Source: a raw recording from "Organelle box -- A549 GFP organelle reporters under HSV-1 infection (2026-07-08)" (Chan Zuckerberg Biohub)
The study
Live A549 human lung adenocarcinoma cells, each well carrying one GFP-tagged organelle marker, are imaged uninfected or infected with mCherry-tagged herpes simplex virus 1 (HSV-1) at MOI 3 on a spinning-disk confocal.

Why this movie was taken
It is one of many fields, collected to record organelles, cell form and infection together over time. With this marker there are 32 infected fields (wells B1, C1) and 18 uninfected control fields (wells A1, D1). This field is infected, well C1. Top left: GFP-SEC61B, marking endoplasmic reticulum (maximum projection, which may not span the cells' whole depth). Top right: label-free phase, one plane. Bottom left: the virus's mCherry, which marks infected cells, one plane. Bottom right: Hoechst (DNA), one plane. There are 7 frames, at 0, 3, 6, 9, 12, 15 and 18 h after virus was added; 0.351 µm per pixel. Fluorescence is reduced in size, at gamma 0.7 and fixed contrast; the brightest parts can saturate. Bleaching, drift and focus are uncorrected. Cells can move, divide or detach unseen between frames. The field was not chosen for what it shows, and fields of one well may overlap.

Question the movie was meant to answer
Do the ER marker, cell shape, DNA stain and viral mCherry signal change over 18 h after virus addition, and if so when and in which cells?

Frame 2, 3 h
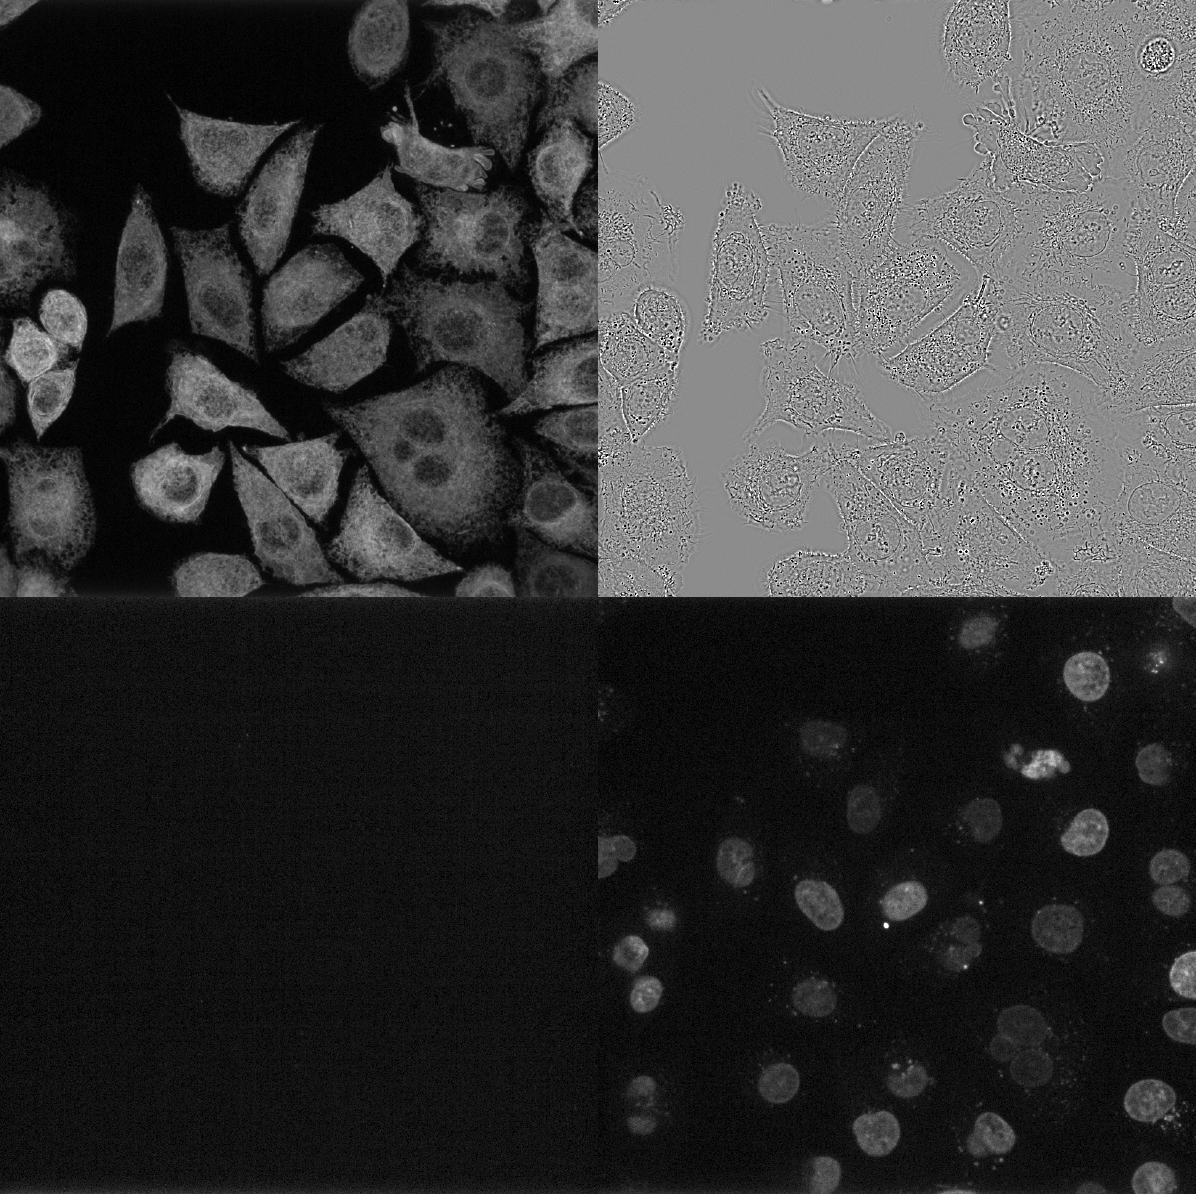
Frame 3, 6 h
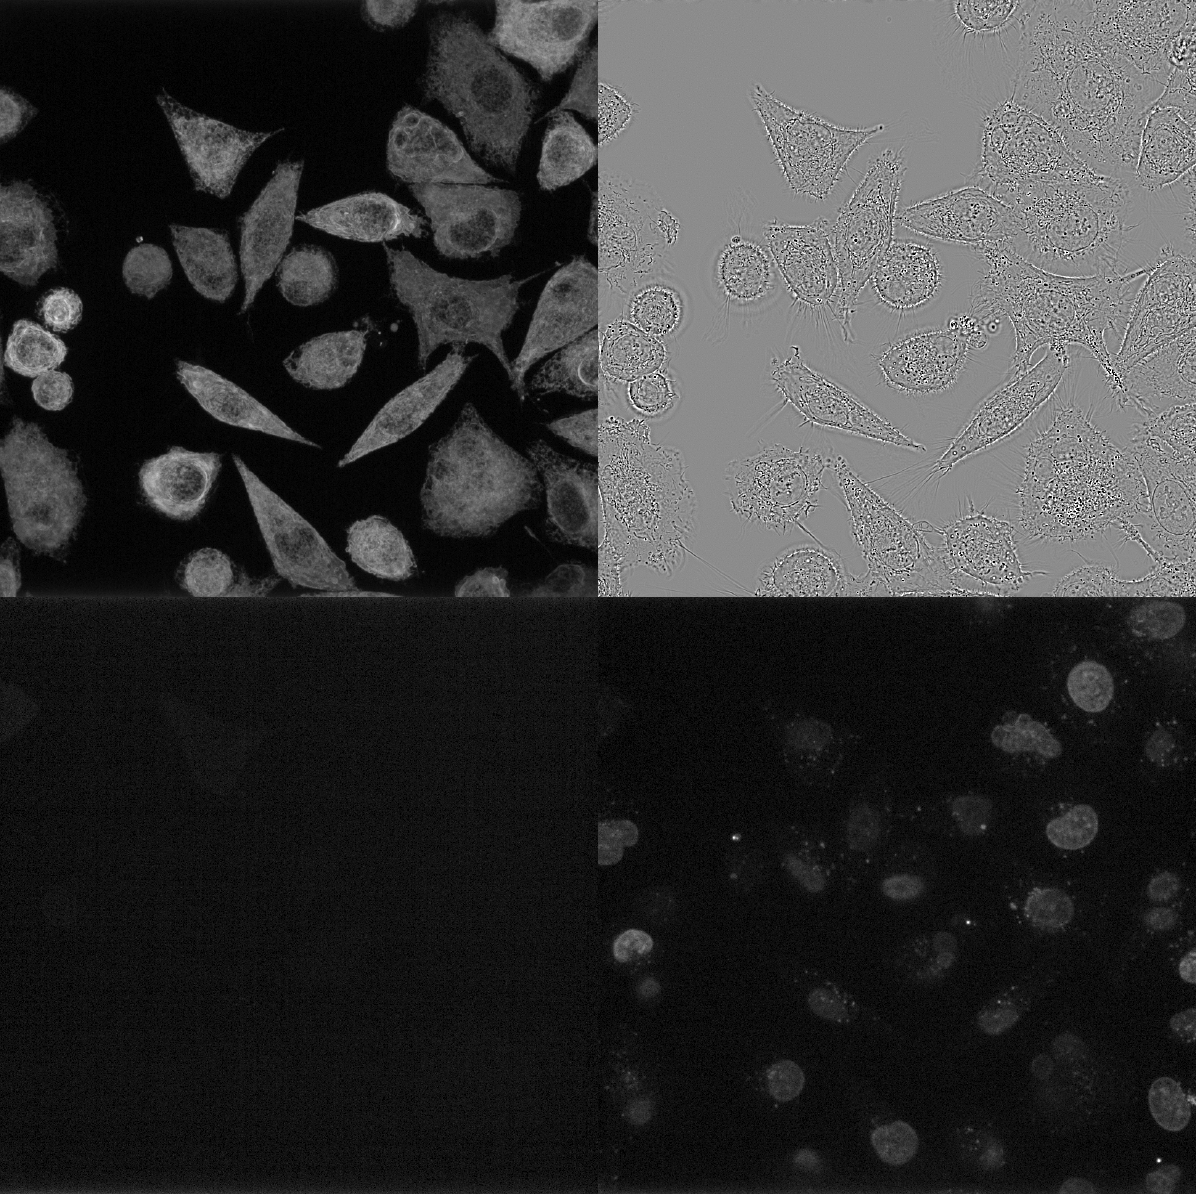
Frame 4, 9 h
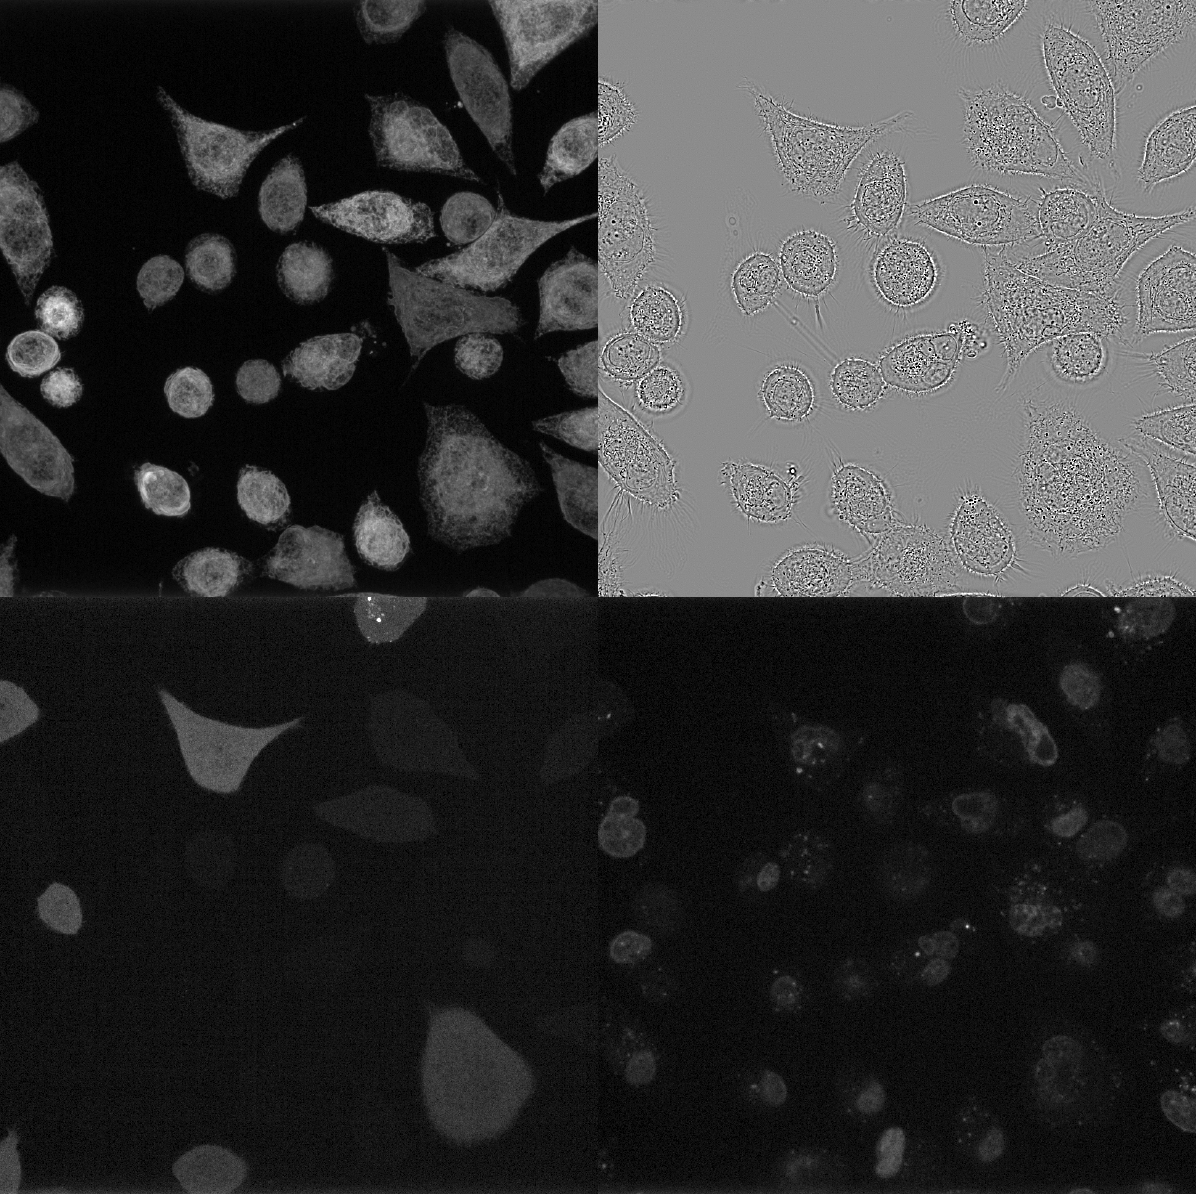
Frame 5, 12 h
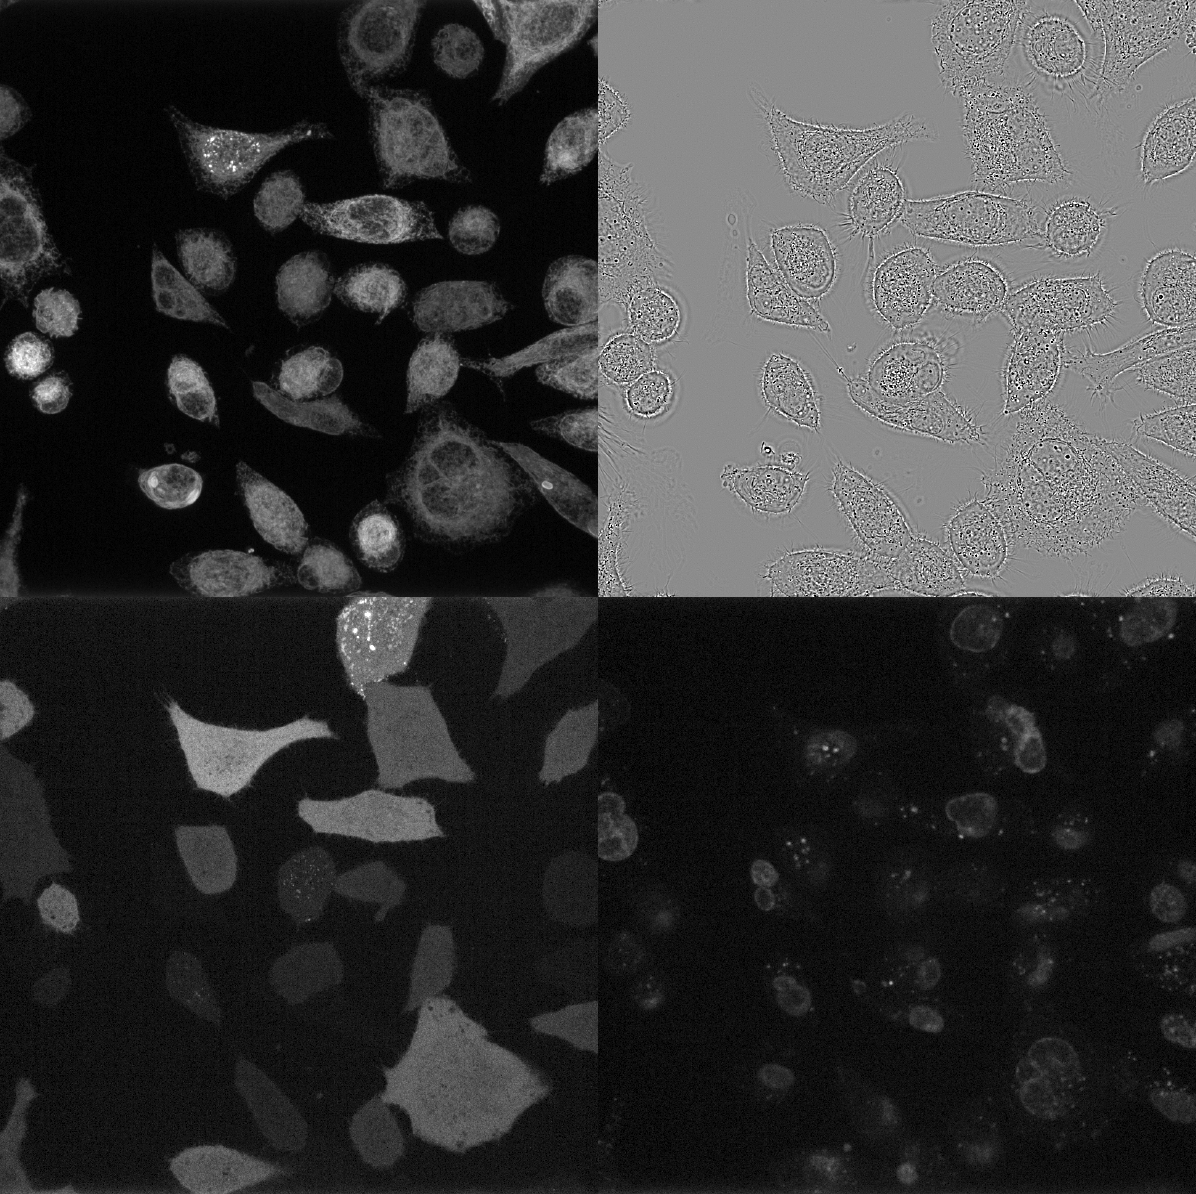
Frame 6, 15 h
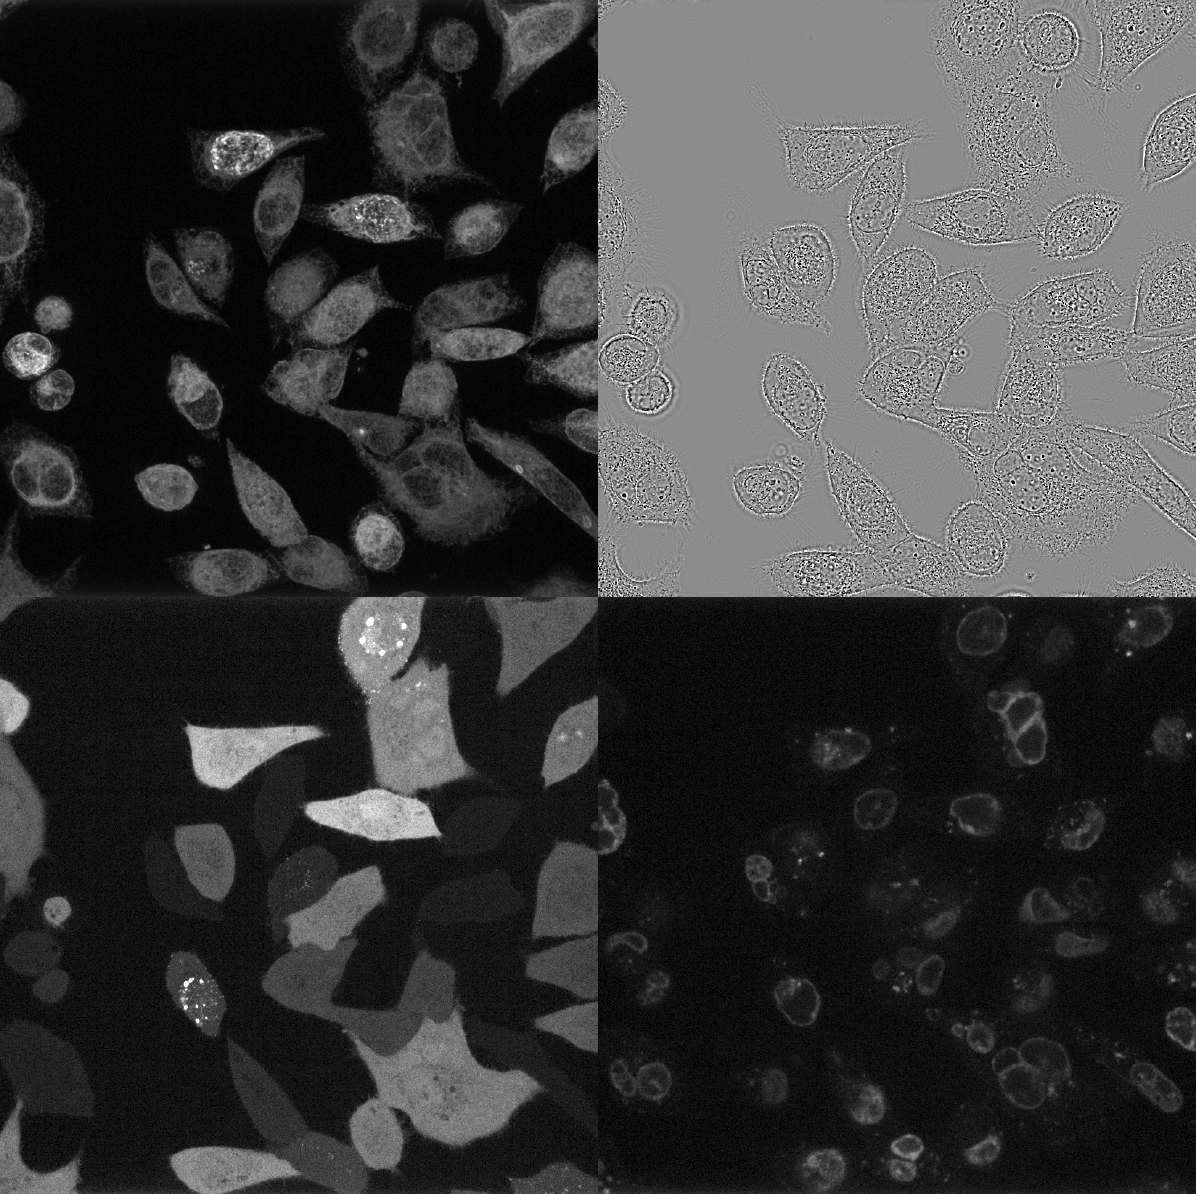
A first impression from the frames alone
Cells contract before detectable mCherry, then many reattach and elongate while viral expression rises. Seen: cell-covered area falls (57% at 3 h, 42% at 6 h, 35% at 9 h in the notes) while most contracting cells show little or no mCherry, and several spheres are elongated again by 12 to 15 h as mCherry appears. The controls examined stay flat. HSV-1 rounding is usually treated as advancing cytopathic effect, so partial recovery during rising expression is unusual. Inference: an early viral product or an inoculum response may transiently release adhesion or raise contractility, and later viral or host activity may restore attachment. Cell identity over 3 h steps is partly uncertain.

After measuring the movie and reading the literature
Infected cells shrink early; few clearly re-spread
Lung cells given herpes simplex virus often pull in within 6 to 9 hours, mostly before the virus's red signal can be seen, and a few later spread or lengthen again, but rounded cells grow back no more often than their unrounded neighbours and the population does not recover.

What could not be tested comes first. There is no mock-inoculum or inactivated-virus control described, no actin or adhesion marker, and only one frame per 3 h, so cause and mechanism are untested. The one test of recovery I could run came out against it: of 16 cells round at 9 h, 4 later grew more than 1.35-fold, against 11 of 40 cells that were not round.

The contraction is real. Uninfected fields gain GFP-covered area, 42 to 85% and 75 to 92% over 18 h, so controls grow rather than stay flat. All four infected fields, from both infected wells, lose cover; the main field falls from 61% at 3 h to 36% at 9 h. Phase shows flat cells becoming spindles and then spheres. The GFP panel is a maximum projection, but four thresholds agree, and in red cells at 12-18 h single-plane mCherry gives almost the same area, though measured inside the GFP outline. Projection, fading or fixed display contrast is therefore unlikely to have produced it. Cell by cell the control comparison is weaker: 21 of 53 infected cells lost over 25% from 3 to 6 h against 1 of 11 controls, p=0.08, because crowded control cells segment badly. Also, 12 of 45 tracked infected cells never contracted by 30%.

Among the 33 that did, 25 contracted before detectable mCherry, 3 in the same frame and 5 after; 20 of the 25 were later seen to turn red. This is before visible reporter, not before infection: 24 of 25 main-field cells are red by 18 h. Contraction time is unrelated to reporter onset, so early viral action and an inoculum response both remain open.

The recovery is mostly not supported. A loose rule scored 9 of 21 round cells as re-spreading, but by eye only 3 are clear, one each in the main field, B1_11 and B1_8. The median strongly contracted cell regained 10% of its lost area; 1 of 21 regained half. Area and aspect ratio around mCherry onset do not change significantly, and no other infected field shows net recovery. Ordinary shape variation and regression to the mean explain most of it.

The nearest paper opened reports a biphasic HSV-1 F-actin response, up at 6 h and down at 12 h, with US3 as regulator; another reports that pUL7-pUL51 preserves adhesion and delays rounding. Early cytoskeletal change and rounding are thus known. What is left is a single-cell description in A549 and three cells worth following at minute intervals.

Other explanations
1. Ordinary shape variation, scatter or regression to the mean explains the recovery (about 65%). For: growth in round cells (4 of 16) is no commoner than in others (11 of 40); smaller cells grow more (rho -0.44); paired changes not significant. Against: 3 cells change beyond measurement error.
2. Contraction is an inoculum or medium response not needing viral genes (about 15-20%). For: unrelated to mCherry onset. Against: develops over 6-9 h and persists. Control treatment is not recorded.
3. Identity swaps over 3 h: one event doubtful (C1_6). Against for the 3 clear cells: small displacement, neighbours accounted for.
4. Mitotic rounding: one B1_11 sphere at 6 h seems to give two cells at 9 h; cannot explain field-wide loss.
5. GFP fading, focus or drift: does not explain contraction.
6. Cell fusion or multinucleate cells enlarging late (appearance only).

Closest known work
Nearest: PMC13431605 (opened, passages): HSV-1 F-actin is biphasic, +47% at 6 h, -46% at 12 h, -55% at 24 h, with US3 identified as key regulator. Same: virus and early-then-late timing. Different: N2A cells, bulk flow cytometry, confocal at 0 and 24 h; no cell area, rounding or recovery in the passages read. Left as new: only the single-cell description that A549 contraction precedes a visible reporter, plus 3 clear re-spreading cells.
PMC5215335 (opened, passages): pUL7-pUL51 stabilises focal adhesions; deletion mutants round faster, clear at 16 h. Different: fixed cells, no return from rounding in the passages read.
PMC10385634 (opened, passages): Rap1b total and active form up at 6 h in corneal cells, with actin remodelling; no contraction over time in the passages read.
PMC5086611 (opened, passages): equine herpesvirus US3, stress-fibre loss and shape change; different virus.
PMC7326776 (opened for matching words): ICP4 time-lapse; no match for rounding, cytopathic or morphology.
PMC7289601, PMC8789845: search openings only.
Recalled, not tested: transient early rounding of fibroblasts by cytomegalovirus.

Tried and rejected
Recovery specific to rounded cells: came out against (4 of 16 vs 11 of 40). Net recovery: not found beyond a 34.4 to 37.6% rise in the main field. Contraction timed to mCherry onset: none. Less contraction in cells already red at 9 h: no (pooled rho 0.09, p=0.55). More area gain in brighter cells: pooled rho 0.31, p=0.011, no single field significant, main field -0.14; not claimed. Cell-level control comparison: 1 of 11 vs 21 of 53, p=0.08; at 12-15 h control segmentation gives more 'shrinkage' than infected (4 of 6 vs 8 of 78), so those tracks are unreliable. GFP threshold or fading as cause: rejected. Maximum projection as cause: rejected for red cells at 12-18 h, where single-plane mCherry area is 0.97-0.99 of GFP-projection area, r 0.99-1.00; red area was measured inside the GFP outline, so this is not fully independent. Phase-texture cover: weak in the main field, flat in C1_6, over-filled; not relied on.

